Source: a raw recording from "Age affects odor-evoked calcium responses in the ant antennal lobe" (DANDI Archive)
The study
The authors image the antennal lobe of living clonal raider ants (Ooceraea biroi) during odour stimulation, to ask whether odour coding differs between two-week-old, nurse-like and two-month-old, forager-like ants. Stimuli are five general odorants, two alarm pheromones (3% or 48% in paraffin oil) and the solvent.

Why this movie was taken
It is one recording of many, not chosen for what it shows, and may be uneventful. A 60-day-old line B worker received 48% propionic acid, a general odorant, triggered from 2.4 to 7.4 s. GCaMP6s in Orco-positive olfactory sensory neurons (ObirOrco-QF2, 15xQUAS-GCaMP6s) reports calcium in their axons in the glomeruli. Two-photon, right lobe; up lateral, right anterior, though the picture may be rotated or mirrored. Top row: mean of 4 planes, 25-70 µm deep; bottom: 4 planes, 85-130 µm. Left: fluorescence; right: dF/F against the first 3 volumes (dark grey no change, brighter a rise, black a fall). 40 volumes, 1.21 s apart, 0-47.18 s; 0.385 µm pixels. Only 8 of 33 planes are used, so some glomeruli are missed. Alignment is in x and y only: depth shifts can cause flicker or mottling, and bleaching slow dimming.

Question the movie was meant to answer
Does calcium change in the lobe around the odour, and if so where, when and for how long?

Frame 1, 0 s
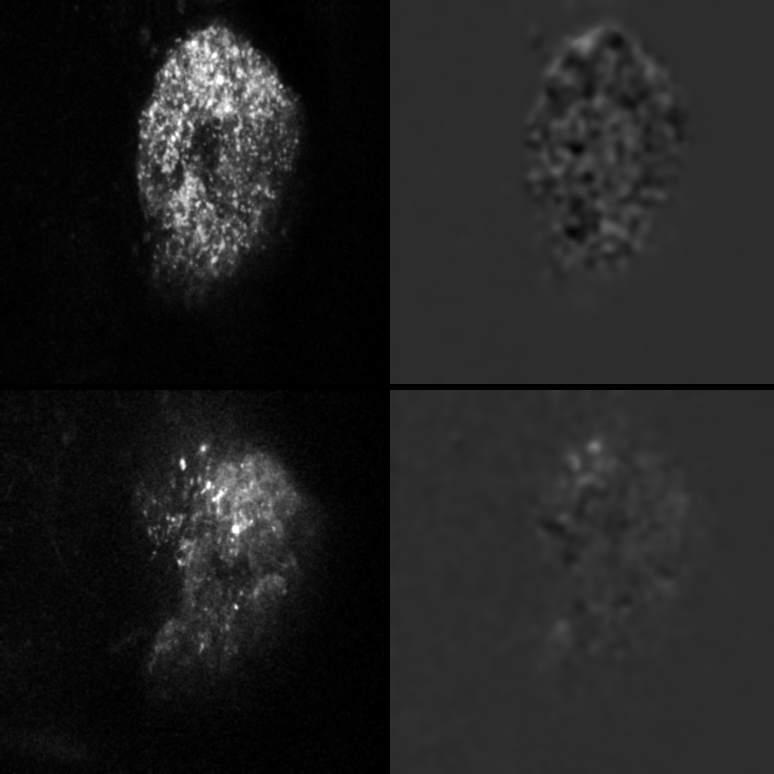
Olfactory sensory neurons from the antenna send their axons into this antennal lobe, where axons sharing a receptor generally converge on one glomerulus and synapse onto projection neurons and local interneurons. Clonal raider ants have about 500 glomeruli, so an odour can be represented by which of them are active. When an odorant opens a receptor-Orco channel, the neuron depolarises and spikes reach its terminals, where calcium enters and drives transmitter release. GCaMP6s reports that presynaptic calcium, lagging and outlasting the spikes somewhat.

The experiment asks which terminals propionic acid recruits, and for how long. In Drosophila, acids are sensed largely by ionotropic receptors without Orco; if ants are similar, part of the response would be invisible here.

The lobe is now at rest, 2.4 s before the trigger. Resting GCaMP6s fills the shallow neuropil with dense puncta, probably axon varicosities, around a weakly labelled core. The deeper neuropil is dimmer and more diffuse, partly from light scattering, with a few bright spots that may be axon segments or terminals. No glomerulus-shaped rise stands out in dF/F: the fine mix of small rises and falls, including faint spots in the deep planes, fits noise or slight depth shifts within the baseline period.

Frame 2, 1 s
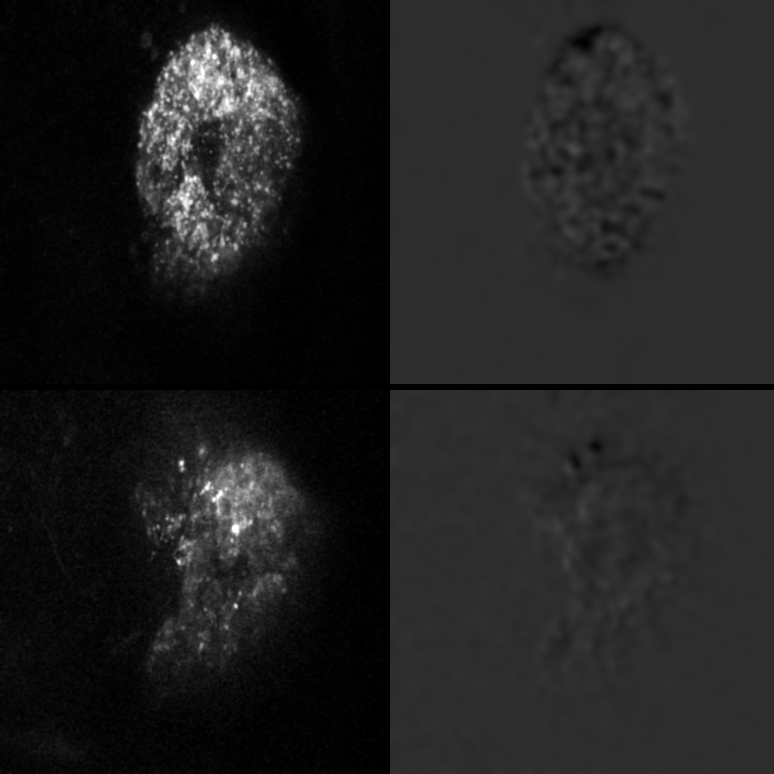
The sensory terminals are still at rest, about 1.2 s before the odour trigger, and no glomerulus shows a sustained calcium rise. The few deep spots along the lateral edge that were slightly bright at 0 s are now dark in dF/F, and the matching puncta have dimmed in fluorescence. Both volumes belong to the baseline, so a spot above its own average in one must fall below it in another. A brief burst of spontaneous spikes in those axons could do this, since insect olfactory neurons commonly fire without odour, but GCaMP6s usually decays over a second or more.

A small shift in depth is more likely: at the same time the weakly labelled core of the shallow neuropil looks darker and better defined, and a thin fibre outside the deep lobe becomes easier to see. This sets the size of flicker that an odour response must exceed, ideally as a rise filling whole glomeruli across several volumes.

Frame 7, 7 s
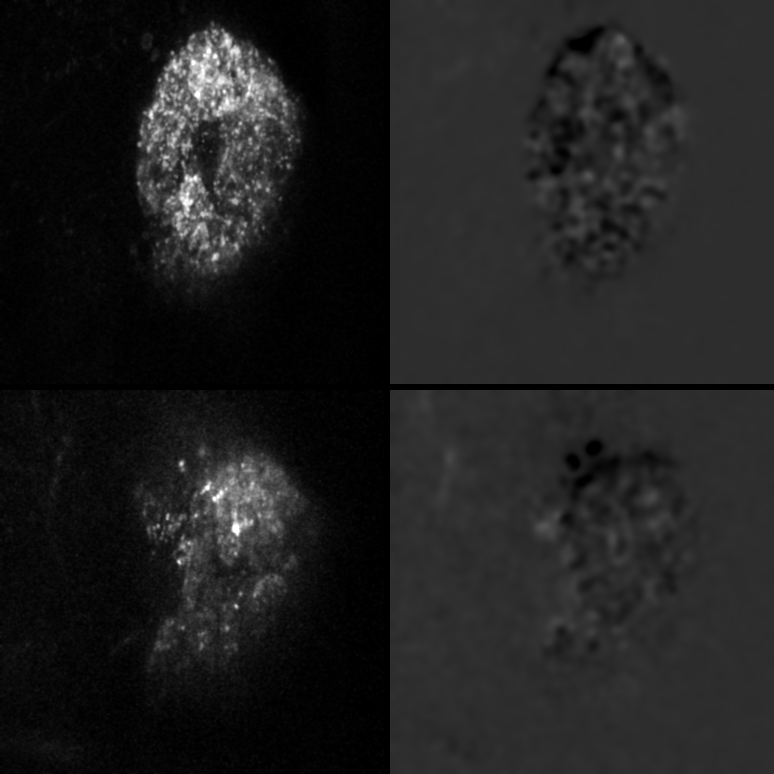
Nearly five seconds after the propionic acid trigger, the Orco-positive terminals show no clear excitatory response: no glomerulus fills with a calcium rise that holds across volumes. The strongest candidate is a patch at the medial-posterior end of the deep lobe, which brightens at 4 s, is gone at 5 s, returns stronger at 6 s and is lost again at 7 s. Terminals driven by a continuous odour should stay loaded with calcium, and GCaMP6s decays slowly. Because much of the lobe brightens and darkens on the same volumes, the brain is probably moving in depth, perhaps from muscle or gut movements.

The shallow neuropil is now dark along its edges and the lateral pair of deep spots has dimmed again, while a fibre outside the lobe has appeared, all fitting a shifted plane. One darkening may be more than that: a posterior-lateral part of the shallow neuropil is about 17% below baseline at 7 s, after smaller falls at 5-6 s, and needs to persist to count as reduced terminal calcium. So does a faint patch on the deep posterior edge, present since 6 s. Weak recruitment, acid sensing without Orco, or responding glomeruli outside these planes remain possible.

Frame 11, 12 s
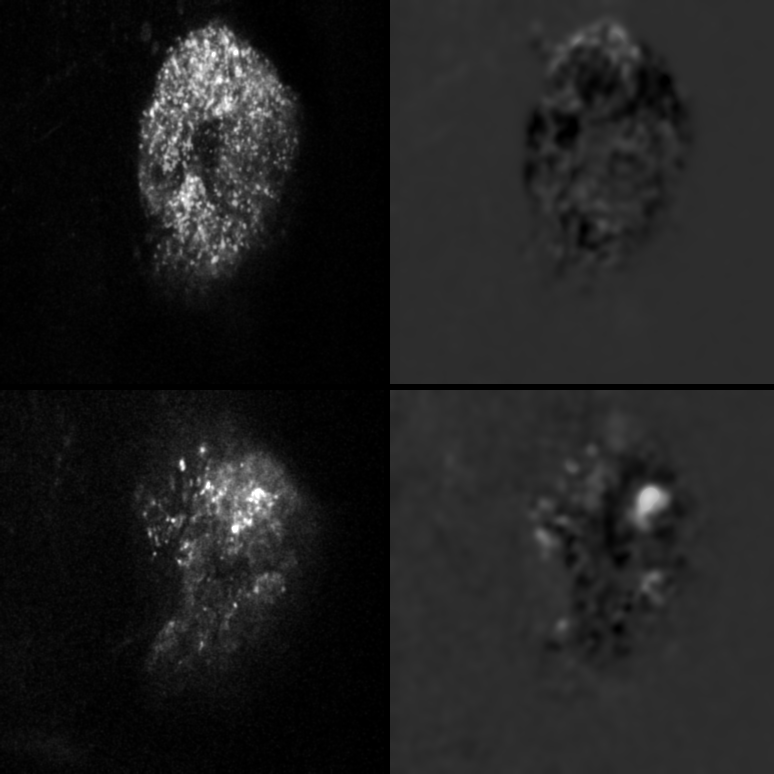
A probable odour response has now appeared: sensory axons in one glomerulus-sized patch, about 10-13 µm across in the anterior-lateral deep lobe, are loading with calcium. GCaMP6s there is only 7% up at 8 s, barely above the flicker, then about 30% at 10 s and 60% at 12 s, with bright puncta at the same place in fluorescence. Depth motion alone is unlikely, since this patch rises steadily while the lateral pair of spots keeps changing. Such focal loading fits axons sharing one receptor converging on one glomerulus.

The rise begins around the trigger's end. In another propionic acid recording from this ant the same site loads from about 5 s, while the odour is still on, and with the alarm pheromone 4-methyl-3-heptanone it does not. That favours odour drive with variable delay over an offset response or chance firing.

A weaker, hook-shaped patch anterior-medially holds from 10 to 12 s, perhaps a second glomerulus; its site also brightens to the alarm pheromone. The posterior-edge patch fluctuates and stays uncertain. In the shallow neuropil, two rounded posterior-lateral areas have fallen to about 25% below baseline, and lateral and anterior-lateral areas are darkening too. Reduced firing or presynaptic inhibition could lower calcium there, though drift is not excluded.

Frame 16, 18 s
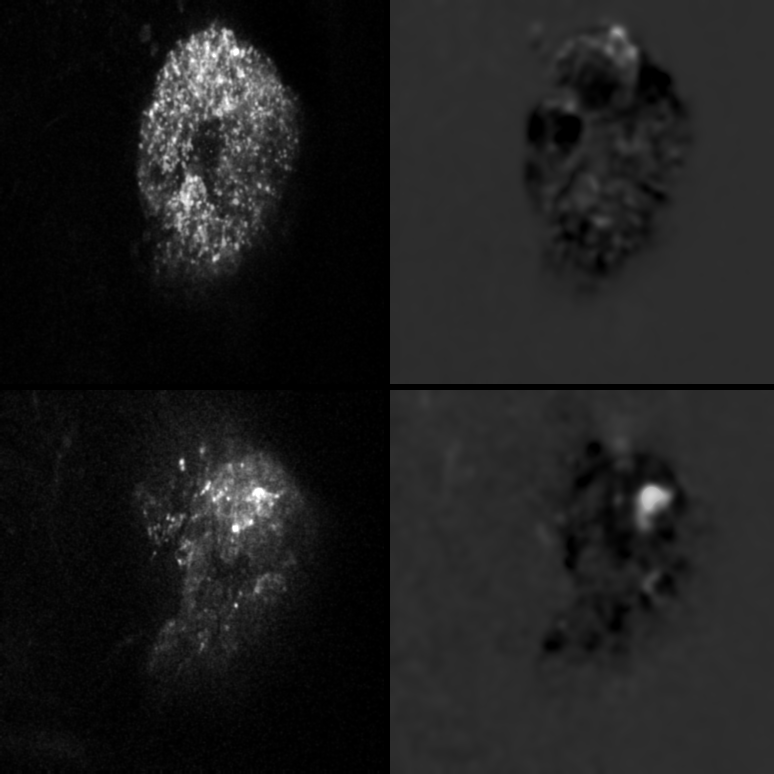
The axons of the anterior-lateral deep glomerulus are holding their calcium rather than clearing it: the patch remains bright in every volume, fullest around 16-17 s at 85-93% above baseline and about a third smaller at 18 s, when the plane shifts, still with bright puncta in fluorescence. That is more than 10 s after the trigger ended, too long for GCaMP6s decay after a brief burst, so these neurons are probably still firing. Lingering odour, slow receptor deactivation or slow calcium clearance could sustain the signal. In Drosophila, intense odour pulses also prolong sensory firing beyond the pulse (PMC4994068).

The anterior-medial hook also persists, weaker and patchier, so a second responding glomerulus remains possible. The posterior-edge patch fades at 13 and 18 s along with the lateral pair of spots, so it now looks like depth motion.

The rounded shallow areas are deepening in place: the posterior-lateral pair reaches nearly 30% or more below baseline, and a lateral and an anterior-lateral area are each about 20-25% below. They deepen while other regions flicker, so terminal calcium may really be falling there. In Drosophila some odorants silence sensory neurons directly (PMC5676773), and GABA receptors can damp their terminals (PMC4994068). A rise along the lateral rim still leaves tilt or drift possible.

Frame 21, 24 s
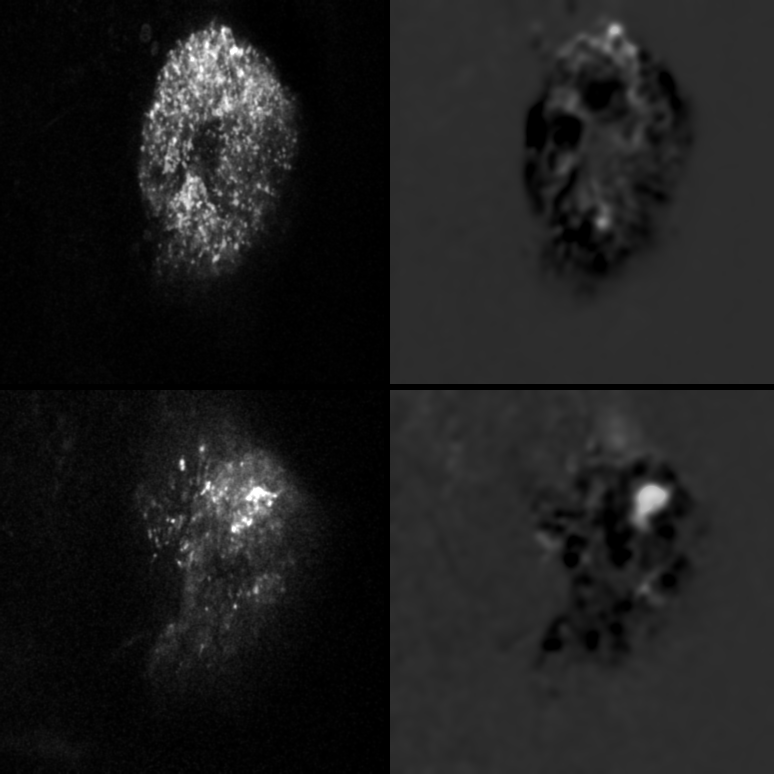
The axons of the anterior-lateral deep glomerulus are still loaded with calcium about 17 s after the trigger ended. The patch stays 55-74% above baseline in every volume, and at 24 s its puncta form a fuller band in fluorescence. One brief calcium load would have largely cleared from GCaMP6s by now, so continued firing remains the best explanation, driven by retained odour or slow receptor deactivation. The anterior-medial hook persists but is thin and broken, so a second glomerulus is still unproven.

One of the shallow falls is reversing: the anterior-lateral area, about 25% below baseline at 21 s, has recovered to about 12% below by 24 s, with a thin arc of rise along its inner edge. Its terminals may be escaping inhibition, or beginning to fire. The posterior-lateral pair stays dark throughout, leaving real suppression there possible, and the lateral area stays about 20% down.

Elsewhere, small dark spots multiply across the deep lobe, and the medial end of the shallow neuropil darkens from 22 s beside a tiny bright spot. Widespread inhibition of terminals could do this, but tissue outside the deep lobe's lateral edge brightens too, so slow depth drift, perhaps with bleaching, is likelier.

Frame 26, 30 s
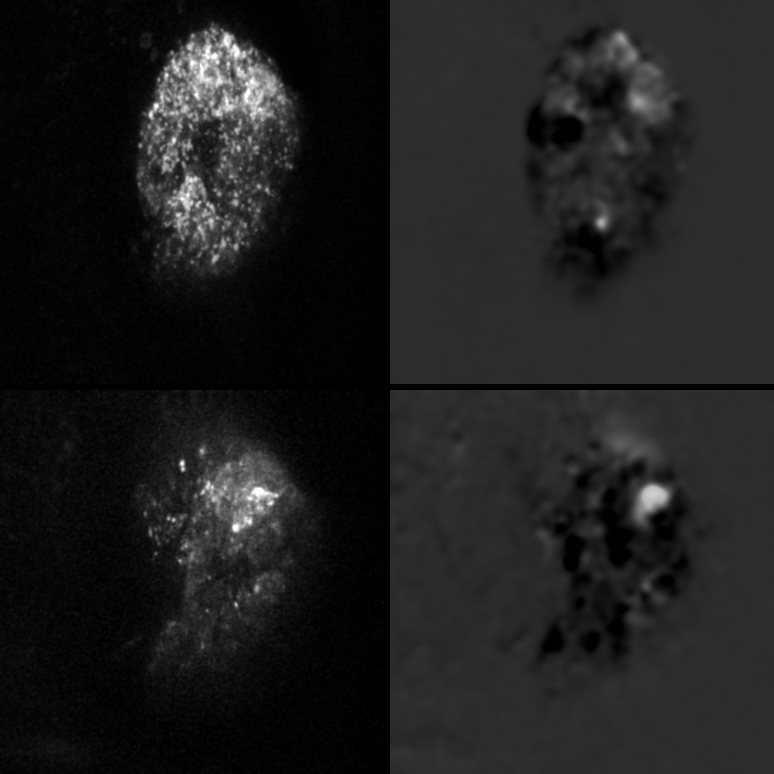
A second group of Orco-positive axons is loading with calcium, in the anterior-lateral part of the shallow neuropil. The area that was below baseline until 24 s crosses it at 25-27 s, then becomes a rounded patch that grows brighter and fuller to about 20% above by 30 s, with brighter puncta in fluorescence. At 24 and 28 s the lobe edge is similarly dark, suggesting a similar plane, yet the patch is stronger at 28 s, so flicker alone is unlikely.

The rise comes some 18-20 s after the trigger ended, but it is probably linked to the odour: in another propionic acid recording from this ant and in two other ants, a similarly placed shallow region also starts to rise in the low twenties of seconds, whereas with 4-methyl-3-heptanone this region falls and stays low. The order, fall then rise, would fit release from inhibition or rebound firing. It lies roughly above the active deep glomerulus, so drift could still shape it.

The deep glomerulus stays loaded but looks slightly smaller by 30 s, perhaps an early decline or drift. The anterior-medial hook remains faint. The paired shallow dark areas persist, whereas the medial darkening deepens at 25 s and then lessens, favouring motion there over inhibition.

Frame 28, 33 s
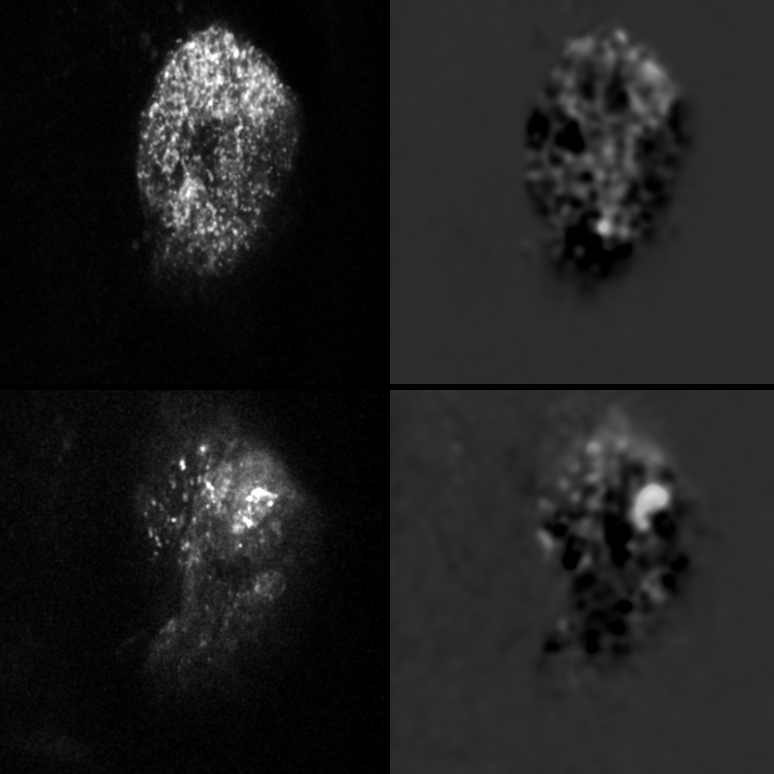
The axons of the anterior-lateral deep glomerulus are still loaded with calcium about 25 s after the trigger ended. The patch is fuller at 31 and 33 s, with a tail extending medially and posteriorly, so the slight shrinkage at 30 s was probably drift rather than early decline. Firing probably continues, sustained by retained odour or slow receptor deactivation.

The second group, in the anterior-lateral shallow neuropil, is holding its calcium: the patch looks broken into mottle by 33 s, but its mean stays about 22-24% above baseline. Scattered puncta on the deep lobe's posterior-lateral side brighten from 31 s, just as fine mottling covers the shallow neuropil, its weakly labelled core fills in and its medial end darkens again. Such simultaneous changes fit a depth shift better than many axons firing together, and that shift explains the change in the patch's texture. Its rise keeping its level through the shift favours real loading over motion.

The anterior-medial deep hook persists weakly, and the paired shallow dark areas remain but change outline, leaving suppression there unproven. The lateral shallow area is recovering toward baseline, though the same shift may contribute.

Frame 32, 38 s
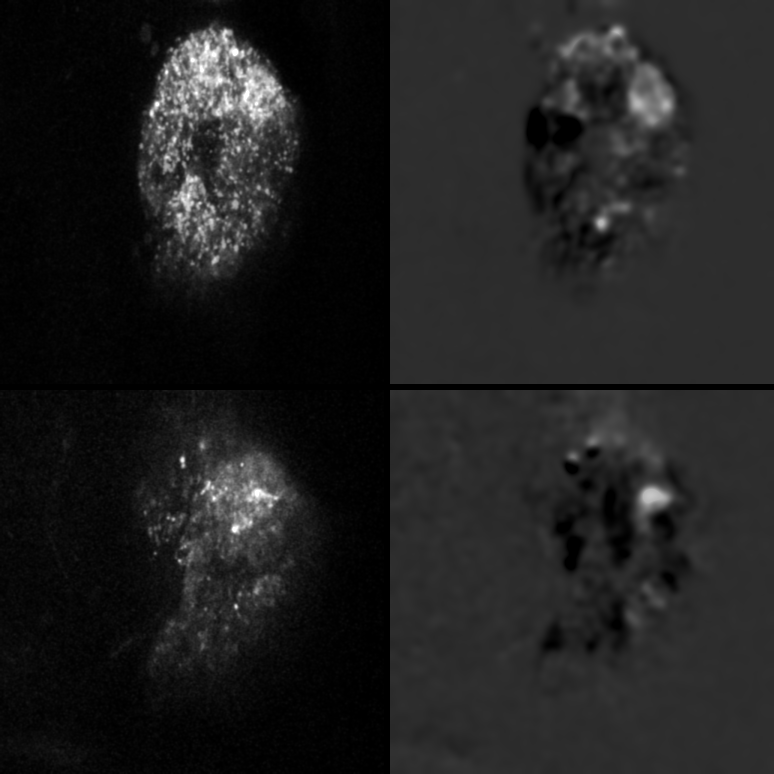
The second group of Orco-positive axons, in the anterior-lateral shallow neuropil, remains loaded with calcium and is climbing again. Its rounded patch stays mottled through 35 s at about 24% above baseline, then becomes full and distinct at 36 and 38 s at over 30%. Meanwhile the mottling and medial darkening recede and the deep posterior-lateral puncta lose their rise, as if the plane has moved back toward its baseline depth. A patch that sharpens as the baseline plane returns is hard to explain by drift alone, so these axons are probably firing.

The deep anterior-lateral glomerulus remains loaded about 30 s after the trigger ended, but its rise drops from about 75% at 35 s to 47% at 38 s and it loses its tail. Part of this coincides with the plane shift. Yet earlier volumes at a similar depth were mostly brighter, about 60-85%, so its firing may also be starting to slow.

The paired posterior-lateral shallow dark areas persist and nearly merge while the medial darkening recovers, which strengthens the case for a real fall in terminal calcium, through reduced firing or presynaptic inhibition. The deep anterior-medial hook remains faint.

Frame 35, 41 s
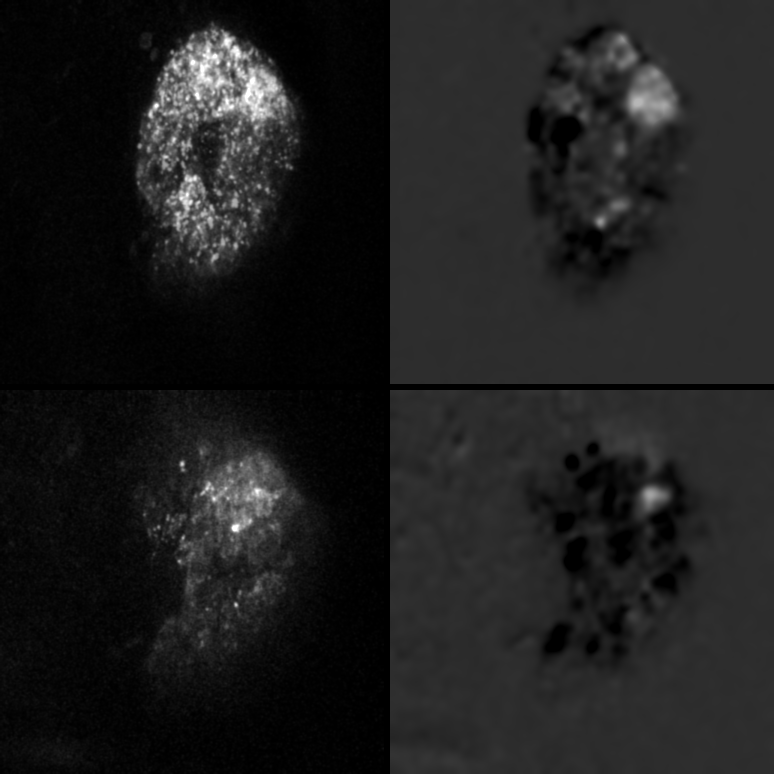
The axons of the anterior-lateral deep glomerulus are losing part of their calcium, more than 30 s after the trigger ended. Their rise drops from 47% at 38 s to about 20% at 40-41 s and their puncta dim in fluorescence; a bright punctum just medial and posterior stays strong, but it was as bright at rest, so it says nothing about firing. Dark spots spread through the deep lobe and the anterior-medial hook almost vanishes, so depth drift contributes. Even so, earlier volumes at a similar depth, between 13 and 29 s, were 46-59% up, so firing has probably slowed.

The second group, in the shallow neuropil, stays loaded, and its patch brightens slightly to nearly 40% above baseline without widening, even as the lateral rim flips from rise to fall. The opposite trends in the two patches favour separate groups of axons with different time courses, although one deep-reaching active region shifting into shallower planes is not excluded.

The paired shallow dark areas persist but change outline, so suppression there remains possible. The lateral shallow area is back near baseline, so the fall there was temporary.

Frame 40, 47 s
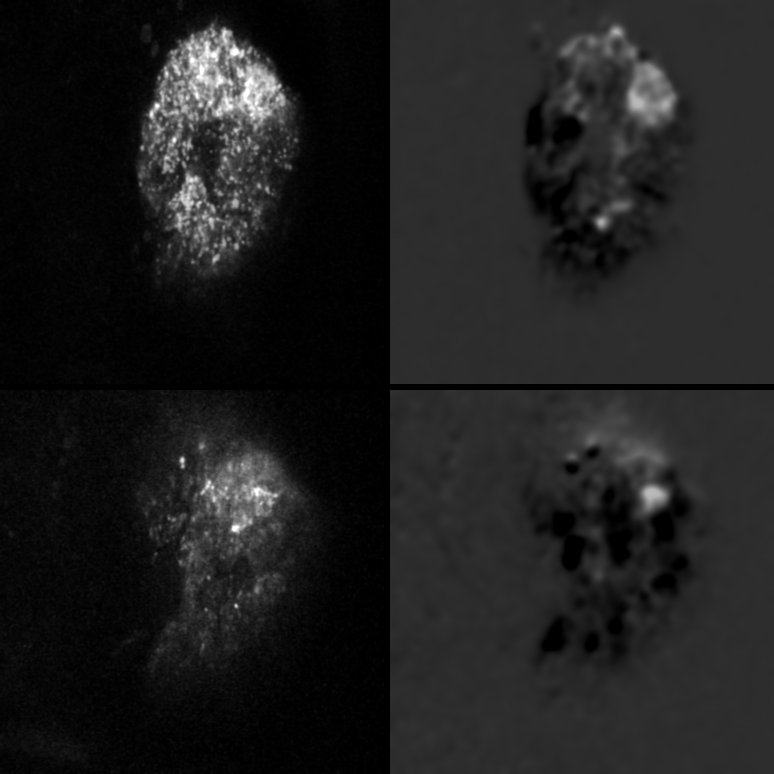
The axons of both anterior-lateral patches, deep and shallow, are still loaded with calcium when the recording ends, about 40 s after the trigger closed. The deep patch is compact and much weaker than before, between 17 and 33% above baseline from 42 s, about half or less of what it showed earlier at a similar depth. So its loss of calcium was largely real and has levelled off, with drift adding the wobble. The shallow patch stays full at about 40%, including at 45-46 s when the medial darkening eases. GCaMP6s alone would not hold a signal this long, so these axons are probably still firing, perhaps from lingering odour, slow receptor deactivation or altered inhibition.

A diffuse rise strengthens along the deep lobe's lateral edge and into the tissue beyond, while the nearby dark pair nearly vanishes at 46 s and becomes a bright-and-dark doublet at 47 s; motion or out-of-focus light explains this better than newly recruited axons. The posterior-lateral shallow dark areas persist, about 30% below baseline, so local suppression remains possible. Two tiny medial shallow spots hold their rise, perhaps a few active varicosities rather than a whole glomerulus.

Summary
Orco-positive sensory neurons carry odour signals from the antenna into the lobe, where axons sharing a receptor generally converge on one glomerulus; GCaMP6s reports the calcium that drives their transmitter release. The terminals were at rest before the trigger (2.4 s) and gave no convincing rise while it was on. From 7-10 s, rounded parts of the shallow neuropil fell below baseline: a posterior-lateral pair that stayed down, and lateral and anterior-lateral areas that later recovered. From about 8 s, axons in a glomerulus-sized patch of the anterior-lateral deep lobe loaded with calcium. The rise was clear by 10 s, strongest at 15-35 s (roughly 55-90%), and fell to about 20-30% from 39 s to the end. A weak anterior-medial hook was clear at 10-12 s and had largely faded by 41 s. The anterior-lateral shallow area turned upward after 21 s, crossed baseline at 25-27 s and reached about 40% by 40 s. GCaMP6s decays too fast to hold these rises alone, so the axons probably kept firing. Depth drift probably caused much of the remaining change.

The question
Yes, calcium changed. The anterior-lateral deep patch rose from about 8 s and lasted nearly 40 s, weakening after 35 s without returning to baseline. The anterior-lateral shallow area was low at 12-24 s and high from 28 s to the end. The posterior-lateral shallow pair was low from about 7-10 s to 47 s, but is less certain as a true fall in calcium. This trial alone cannot prove the cause, but other recordings support odour drive. In a second propionic acid trial in this ant the deep site rose from about 5 s and the shallow site rose late again, and two other ants showed a similar late shallow rise. With 4-methyl-3-heptanone in this ant neither site rose. A solvent trial was not compared, and unsampled planes or receptors without Orco could hide other responses.

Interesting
1. The deep glomerulus responds late and stays loaded, and its delay differs between trials (about 5 or 8 s). Variable odour arrival, retained odour or slow receptor deactivation could explain this; spontaneous firing or an offset response is less likely, because the site rose in both propionic acid trials, once during the odour. An odour sensor at the antenna and longer recordings would separate these.

2. The anterior-lateral shallow area falls first and rises about 20 s after the odour ends. A second propionic acid ant shows the same fall then rise, so release from inhibition or rebound firing is attractive. I am fairly confident in the rise: it held when the plane shifted and when it returned near baseline, and it grew as the deep patch weakened. Whether it is one glomerulus or several is unclear; imaging all 33 planes with a calcium-independent red marker would tell.

3. The two rounded posterior-lateral dark areas keep their place while other regions flicker. In the second propionic acid trial both also fell, but with 4-methyl-3-heptanone only the outer one did. The inner area is therefore the better candidate for odour-evoked inhibition, either presynaptic or through silenced sensory neurons, as known in Drosophila (PMC5676773, PMC4994068); confidence is moderate. The red marker would exclude drift, and blocking GABA receptors, with antennal recordings, would separate the two.

